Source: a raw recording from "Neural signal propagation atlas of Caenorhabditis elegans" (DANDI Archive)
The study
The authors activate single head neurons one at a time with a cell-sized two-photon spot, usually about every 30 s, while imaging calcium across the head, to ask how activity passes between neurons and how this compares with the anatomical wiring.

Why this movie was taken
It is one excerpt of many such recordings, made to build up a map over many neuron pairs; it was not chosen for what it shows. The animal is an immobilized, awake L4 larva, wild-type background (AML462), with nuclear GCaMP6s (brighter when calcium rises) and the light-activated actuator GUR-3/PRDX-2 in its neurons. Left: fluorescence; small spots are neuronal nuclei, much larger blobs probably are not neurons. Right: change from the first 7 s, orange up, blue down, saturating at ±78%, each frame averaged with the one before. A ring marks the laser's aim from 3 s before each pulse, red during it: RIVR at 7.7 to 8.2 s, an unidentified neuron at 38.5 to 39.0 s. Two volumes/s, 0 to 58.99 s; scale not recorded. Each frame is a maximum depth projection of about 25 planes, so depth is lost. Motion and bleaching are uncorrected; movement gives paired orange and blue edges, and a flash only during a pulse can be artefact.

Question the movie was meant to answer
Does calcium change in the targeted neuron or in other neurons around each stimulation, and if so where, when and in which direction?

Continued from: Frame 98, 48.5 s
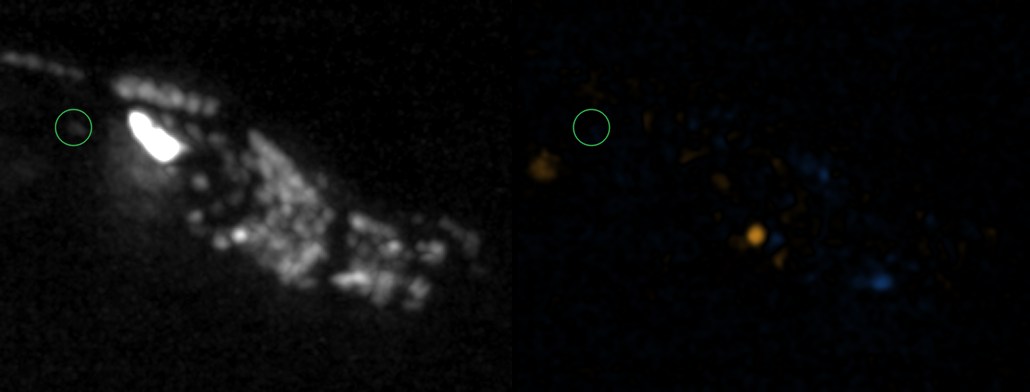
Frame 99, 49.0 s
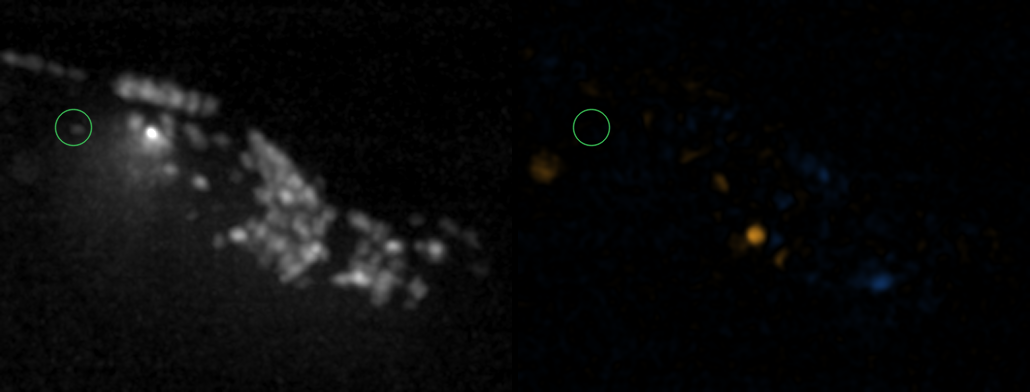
The network is essentially unchanged over this half second. The newly targeted neuron still shows no calcium rise 10.5 s after its pulse began: its faint nucleus looks slightly more compact, but the change map is flat inside the ring, so a different depth sample explains this better than calcium entry.

RIVR's neighbour keeps its raised calcium with about the same excess, although its nucleus looks dimmer than at 48.5 s. The non-neuronal body has shrunk to a small core and nearby nuclei have appeared, the usual alternation. RIVR's own excess stays weak. The small nucleus on the neighbour's anterior side stays raised.

The isolated neuron regains the little excess it lost at 48.5 s. That reversal within one volume is flicker or drift, not a new calcium event. The bright anterior nucleus stays about 30% below its early level; half a second is too short to show its slow decline. The body-side patch also persists without growing.

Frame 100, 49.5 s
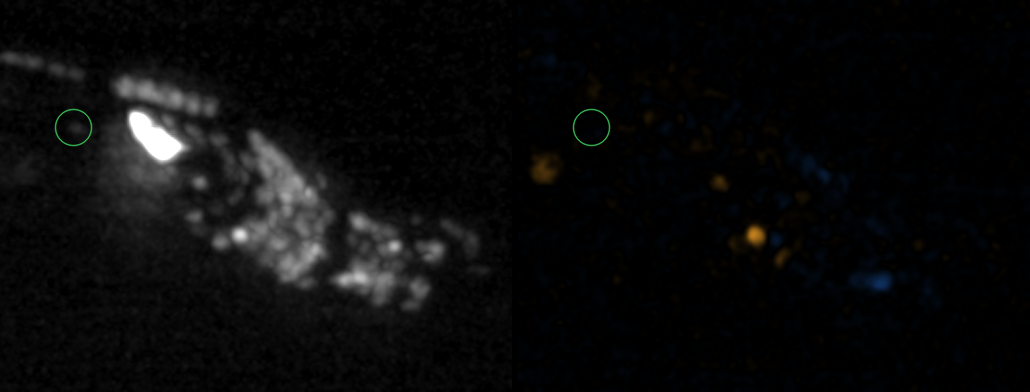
The network again changes little. The targeted neuron still shows no calcium rise 11 s after its pulse began: the change map stays flat inside the ring. Its nucleus is fainter and more diffuse than at 49.0 s, so the compact look noted then was indeed depth sampling.

RIVR's neighbour keeps its calcium raised about 37 s after it first left baseline, at a little over half of its peak excess. In other work some *C. elegans* neurons, such as RMD, hold bistable plateau potentials [PMC6602206]; something similar could sustain this signal without continuing input, but calcium alone cannot show that. RIVR's nucleus looks brighter only as the non-neuronal body returns to saturation, and its excess stays weak.

The isolated neuron's excess is slightly smaller, within flicker. The bright anterior nucleus remains about 30% down. Its dimming is the same in both kinds of volume and has no matching rise beside it, so falling calcium explains it better than drift. The body-side patch is unchanged.

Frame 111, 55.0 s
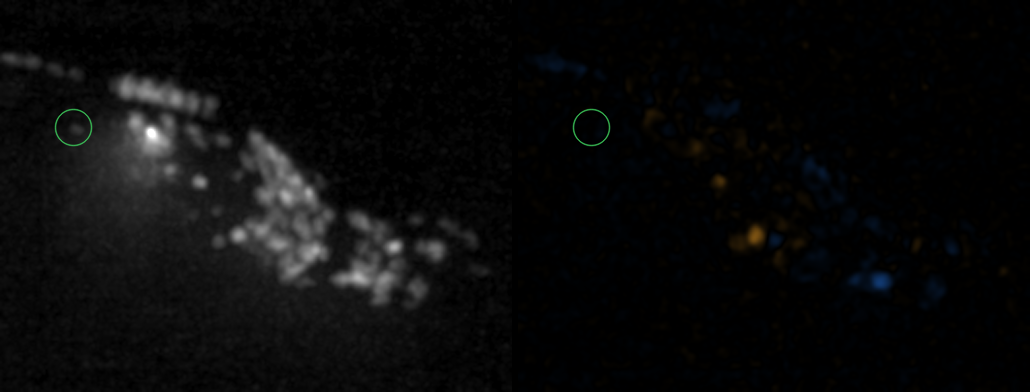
RIVR's neighbour is slowly losing calcium: it stays well above its early level through 54.0 s, then drops at 55.0 s, when its nucleus is clearly dimmer than in the like-sampled volumes at 52.0 to 54.0 s. The non-neuronal body's core also shrinks, and decreases spread to the ventral cord and several ganglion sites, so a depth shift probably deepens this dip, as at 39.0 and 46.0 s. The volumes that swing least show a gentler decline from 49.5 s, which points to calcium clearance as a long depolarization ends. The isolated neuron's nucleus stays bright, so the loss is not uniform.

RIVR's excess grows from 50.0 to 52.0 s along with the non-neuronal body's rim and weakens by 53.0 s, again favouring drift over renewed calcium entry. The small nucleus on the neighbour's anterior side stayed raised from 48 to 54 s and weakens in the same shift.

The targeted neuron shows no calcium rise 16.5 s after its pulse began. The body-side patch fades from 53.0 s and is gone by 55.0 s without any change in that neuron, so the patch does not report its activation. The bright anterior nucleus has fallen further, to about 35 to 40% below its early level, continuing its progressive decline.

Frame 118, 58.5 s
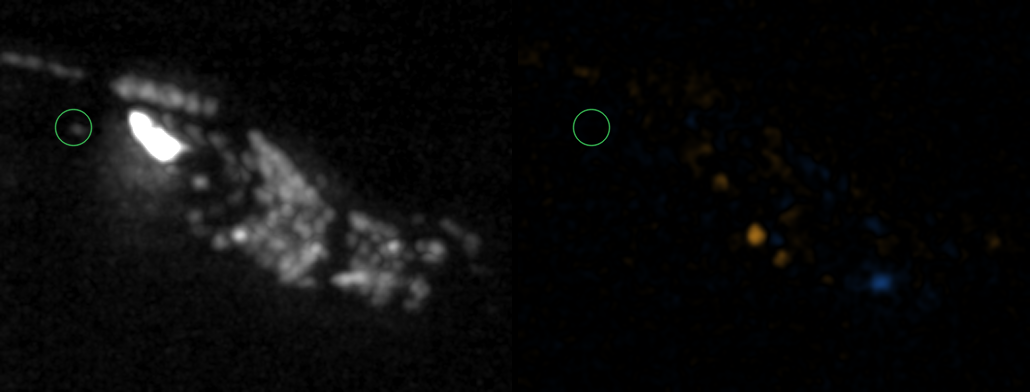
RIVR's neighbour still has clearly raised calcium at the end of the recording, but at only about half of its peak excess. Its signal weakens again at 57.0 s and recovers from 57.5 to 58.5 s. Over the same seconds the ventral cord flips from a decrease to a faint increase, and several ganglion decreases ease, so the dips at 55.0 and 57.0 s were mostly depth shifts on top of a slow decline.

RIVR loses its excess by 57.5 s and has not regained it. Its earlier, modest rise after the pulse has thus largely ended, while the neighbour's continues. The small nucleus on the neighbour's anterior side is distinct again by 58.0 s. It has been raised, apart from these dips, since about 48 s, so it may be another neuron gaining calcium late, although drift remains possible in so faint a cell.

The second target shows no detectable calcium rise 20 s after its pulse began. The bright anterior nucleus is at its lowest, nearly 40% below its early level, a decline that began well before that pulse. The neighbour's sustained rise followed RIVR's pulse, but one trial cannot show that the pulse caused it.

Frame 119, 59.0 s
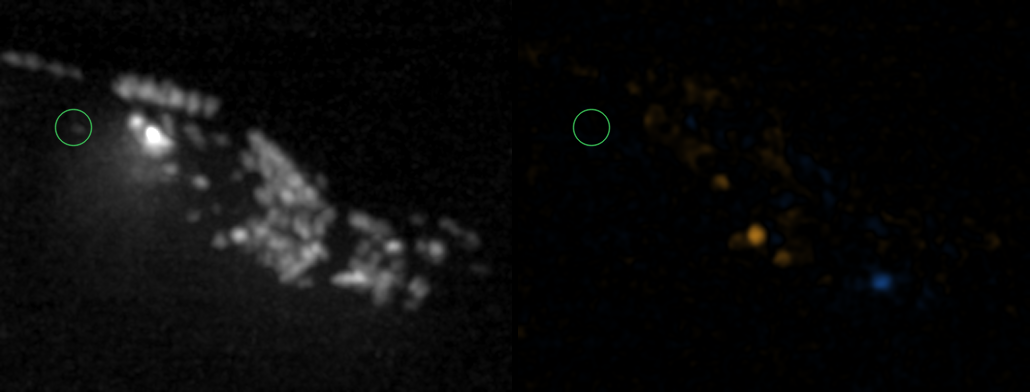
The network ends much as it was at 58.5 s. RIVR's neighbour still has raised nuclear calcium, about 47 s after first leaving baseline, with its excess about unchanged over this half second. A long depolarization that is slowly ending remains the likeliest basis, whether evoked or spontaneous.

RIVR regains a faint excess. The rim of the non-neuronal body rises with it, repeating their earlier pairing and favouring a depth shift over calcium entry. The body's shrinkage to a core, with nuclei appearing nearby, is the usual alternation in depth sampling.

The small nucleus on the neighbour's anterior side is still raised, slightly more diffuse in this depth sample. The isolated neuron stays modestly raised. The second target shows no detectable calcium rise 20.5 s after its pulse began, and its fainter nucleus fits the depth change. The bright anterior nucleus remains far below its early level, but that decrease predates the second pulse and is not evidence of evoked inhibition.

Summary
Head neurons in *C. elegans* signal largely through graded potentials, passing activity by synapses, gap junctions and peptides. Nuclear GCaMP6s reports the resulting calcium with a delay. Here most neurons stayed near baseline, and a few around RIVR changed in sequence after its pulse at 7.7 to 8.2 s. A neuron two cells anterior to RIVR rose first, by 9.5 s, held about a quarter to a third above baseline, and returned by about 22 s. The neuron between them rose from about 12 s, more than doubled by 23 s, held a plateau to about 38 s, then lost roughly half its excess by 59.0 s. RIVR itself rose modestly from about 13 s; its fast swings follow depth drift, but the rise survives when similar depths are compared. An isolated neuron brightened briefly at 14 to 18 s and clearly from 27.5 s. The second target, pulsed at 38.5 to 39.0 s, stayed flat for 20 s. One bright anterior nucleus dimmed steadily from about 30 s to nearly 40% below its early level. The large body's blinking reflected alternating depth sampling.

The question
The movie answers partly. Around RIVR's pulse, RIVR shows no immediate change (8.0, 8.5 s) and probably a delayed, modest rise (15.0, 22.5 s). The first increase is in a nearby anterior neuron, transient from 9.5 to about 22 s. RIVR's immediate neighbour increases later and most strongly (22.5, 36.5 s) and is still raised at 59.0 s. The isolated neuron's rise comes later still. Around the second pulse, neither target nor any other neuron shows a clear evoked change (39.0 to 59.0 s), though the target's faint nucleus could hide a small response. Two neurons fell below their early level, the first responder from about 33 s and the bright anterior nucleus from about 30 s; both falls predate the second pulse, so no convincing inhibition was evoked. The increases follow RIVR's pulse, but one trial cannot distinguish transmission from RIVR, direct activation at the laser's edge, or spontaneous activity.

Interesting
1. Three neighbouring neurons rose in order, the anterior one first and RIVR last, and one stayed raised for about 47 s after a half-second pulse. I am fairly sure of the order and of the long rise, not of the cause. In other recordings of this dataset, a targeted M1 rose within seconds and stayed raised for tens of seconds, AINL climbed slowly for about 15 s, and ASJL did not respond, so slow, long signals are not unusual here. A plateau potential, lasting GUR-3/PRDX-2 signalling, or peptide input could explain it. Repeated and sham pulses, pulses aimed at each of the three cells, *unc-31* mutants lacking dense-core vesicle release, and voltage recording would separate these.

2. One bright anterior nucleus declined progressively from about 30 s, in both kinds of volume, while other bright nuclei hardly dimmed. Tonic activity probably fell there; my confidence is moderate, since slow local movement could contribute. A calcium-insensitive red reference with motion tracking, and unstimulated recordings, would test it.

3. A rounded structure toward the body, larger than a neuronal nucleus, more than doubled in brightness twice for about 6 s (14.0 to 20 s and 46.5 to 53 s), some 6 and 8 s after the two pulses. It did not move and looked alike in both depth samples, so a signal in a non-neuronal cell, perhaps gut, is likelier than drift. Confidence that the pulses caused it is low with two events. Longer recordings with and without pulses, and a tissue marker, would test it.

